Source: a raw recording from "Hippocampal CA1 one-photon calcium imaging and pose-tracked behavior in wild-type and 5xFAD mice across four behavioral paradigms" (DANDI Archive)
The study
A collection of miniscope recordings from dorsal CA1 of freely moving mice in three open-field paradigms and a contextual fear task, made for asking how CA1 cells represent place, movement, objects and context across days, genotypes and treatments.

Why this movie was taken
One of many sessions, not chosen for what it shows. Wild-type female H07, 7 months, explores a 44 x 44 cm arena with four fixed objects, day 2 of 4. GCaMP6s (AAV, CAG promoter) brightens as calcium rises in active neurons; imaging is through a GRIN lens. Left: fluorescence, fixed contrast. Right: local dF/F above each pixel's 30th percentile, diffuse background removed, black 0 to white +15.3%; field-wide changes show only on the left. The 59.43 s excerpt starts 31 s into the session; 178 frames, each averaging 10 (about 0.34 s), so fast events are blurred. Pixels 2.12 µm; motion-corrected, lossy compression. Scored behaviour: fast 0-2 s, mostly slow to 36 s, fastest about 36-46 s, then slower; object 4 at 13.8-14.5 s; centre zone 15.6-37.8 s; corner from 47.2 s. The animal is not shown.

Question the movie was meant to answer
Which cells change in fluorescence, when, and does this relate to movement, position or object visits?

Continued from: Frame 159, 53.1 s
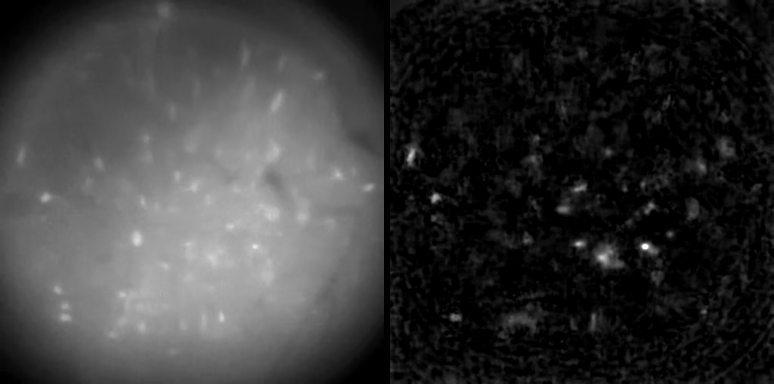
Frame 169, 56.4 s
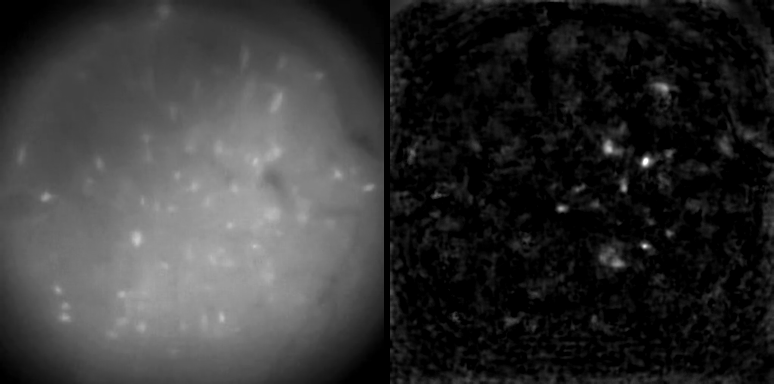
CA1 hands its activity from the group below the old chain to cells farther up the field, although the mouse is still scored in the corner and moving more slowly. The blurred site I noted at 53.1 s was an in-focus soma starting to rise: it is compact and intense by 53.7 s, stays high to about 55.7 s and has dimmed by 56.4 s, which suggests spiking continued for a while before calcium cleared. The soma below the old chain weakens from about 55.4 s, consistent with its firing tapering off, while the broad pair beside it persists.

Above them, one soma builds gradually from 53.7 s, probably through repeated spikes. A neighbour just left of the dark vessel instead jumps from undetectable at 55.4 s to intense at 55.7 s, as a strong burst would produce. A blurred cell higher up joins at 55.7 s, and a small site below them is clearer by 56.4 s.

The left-margin cell finally fades and diffuse fluorescence dims, so new bursts appear without a field-wide rise. Small position changes or internal drive could select these cells.

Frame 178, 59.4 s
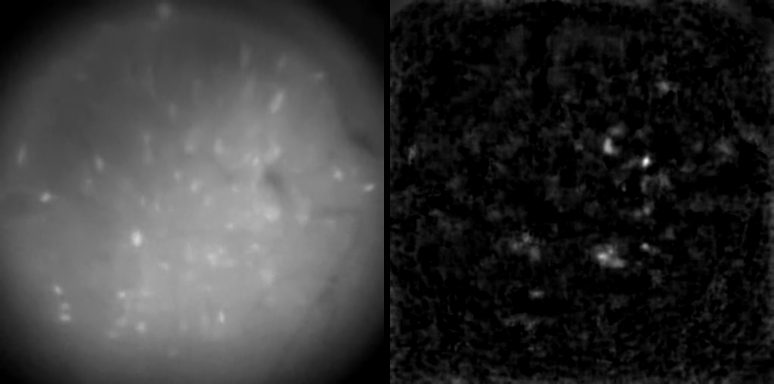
CA1 lets several brief bursts run down while a few neurons keep or regain their calcium, with the mouse still in the corner at slower speed. The mid-field soma is nearly gone by 57.1 s, when a compact soma to its lower left appears and then fades by 58.4 s, consistent with another short burst. The cell left of the dark vessel decays until 58.4 s and brightens modestly by 59.1 s, suggesting a few new spikes, while the gradually built soma beside it stays active.

In the broad pair, the right member dominates until 57.8 s. The left then becomes stronger at 58.4 s and both are brighter by 59.1 s, so these neighbours fire partly independently.

Soft patches below the vessel cell and left of the broad pair emerge at 59.1 s as diffuse fluorescence recovers slightly, perhaps from deeper cells and neuropil, though a small focus shift is possible. Turnover within one corner again argues against zone or speed alone selecting these cells.

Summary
CA1 neurons spike sparsely; calcium enters with each burst, and GCaMP6s reports it with a fast rise and slower decay. Throughout, small active sets replaced one another, through both brief transients and prolonged activity. A lower-left pair was high during the opening run and declined before 14 s; at 43-44 s only its lower member returned, beside a soma that had been dark at first. A compact soma overlapping the large bright cell became intense at 13.4 s, about 0.4 s before the scored visit to object 4, stayed high to about 23.5 s with fresh rises near 18 and 21.5 s, and rebounded at 28.9 and 30.6 s. A mid-field soma burst at 0.3, 17.8, 29.2, 32.2 and 34.9 s. The right cell of the left-hand pair was prominent from about 11 s, weakened by 38.9 s and was nearly silent by 43 s. Several mid-field cells rose together near 18.5-18.8 s, and a chain of neighbours formed at 47-48 s, while other onsets were staggered. Diffuse fluorescence rose by about half for the later run, probably from neuropil and deep cells, with smaller rises near 15 and 50 s. Turnover continued in the corner to the end.

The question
Partly. The movie shows clearly which cells change and when; for single cells the relation to behaviour is only suggestive. Movement has the best support, at the level of the whole field: diffuse fluorescence follows speed with a lag of about 1 s (r about 0.92), falls as the run slows after 40 s, and shows small rises where mean speed reaches only 4 cm/s. Five other recordings from the study show the same sign (r 0.63-0.94), including this mouse a day earlier. It is not an exact match, because the rise before the later run began at 33.9 s, at a mean speed near 1 cm/s, so arousal may contribute. Scattered weak signals are also commoner around the runs: at one threshold, 47 of 138 sites are raised at the start, about 7 in 24-34 s and 33 at 46 s. Object 4 is weakly supported: three sites switched on together just before the one visit, and the compact soma and both cells of the broad site fired again without one. Active sets changed within the centre zone (15.6-37.8 s) and corner (47.2-59.4 s), and the repeatedly bursting mid-field soma fired both by the wall while running and in the centre while slow, so neither zone nor speed alone selects single cells. Testing place coding needs the position trace and repeated passes.

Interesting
First, running added a field-wide, blurred light and a partly recurring constellation of weak, often elongated signals, present at 0.0 and 42-46 s, weak near 15-17 s and absent at 35.3 s. Sharp cell bodies gained little contrast as the haze brightened, which argues against brighter illumination, and no sideways shift above about 1 µm was detected. Blood-related changes at running onset are nearer 1% in GFP-labelled cortex (PMC12119086). Movement-linked neuropil and out-of-focus activity is likely; I am fairly confident of the speed link, less of the source, because small focus changes remain possible. A calcium-insensitive reference channel would test it.

Second, the soma recruited near object 4 stayed high for about ten seconds, with renewed rises, then rebounded twice. Prolonged firing in a place field while the mouse lingered, or an internally sustained state, could explain it. I am fairly confident of renewed spiking, less of its cause; unaveraged traces, position and object-removal trials would help.

Third, cells brightened together at 13.4 s, near 18.5 s and at 47-48 s. Shared input or reduced inhibition is possible. Overlapping fields could mimic it, although neighbouring CA1 cells show no general tendency to share fields in other freely moving mice (PMC12933062), and so could optical crosstalk between adjacent cells. Confidence is low; source-separated full-rate traces, shuffled timing controls and simultaneous ripple recordings would test it.

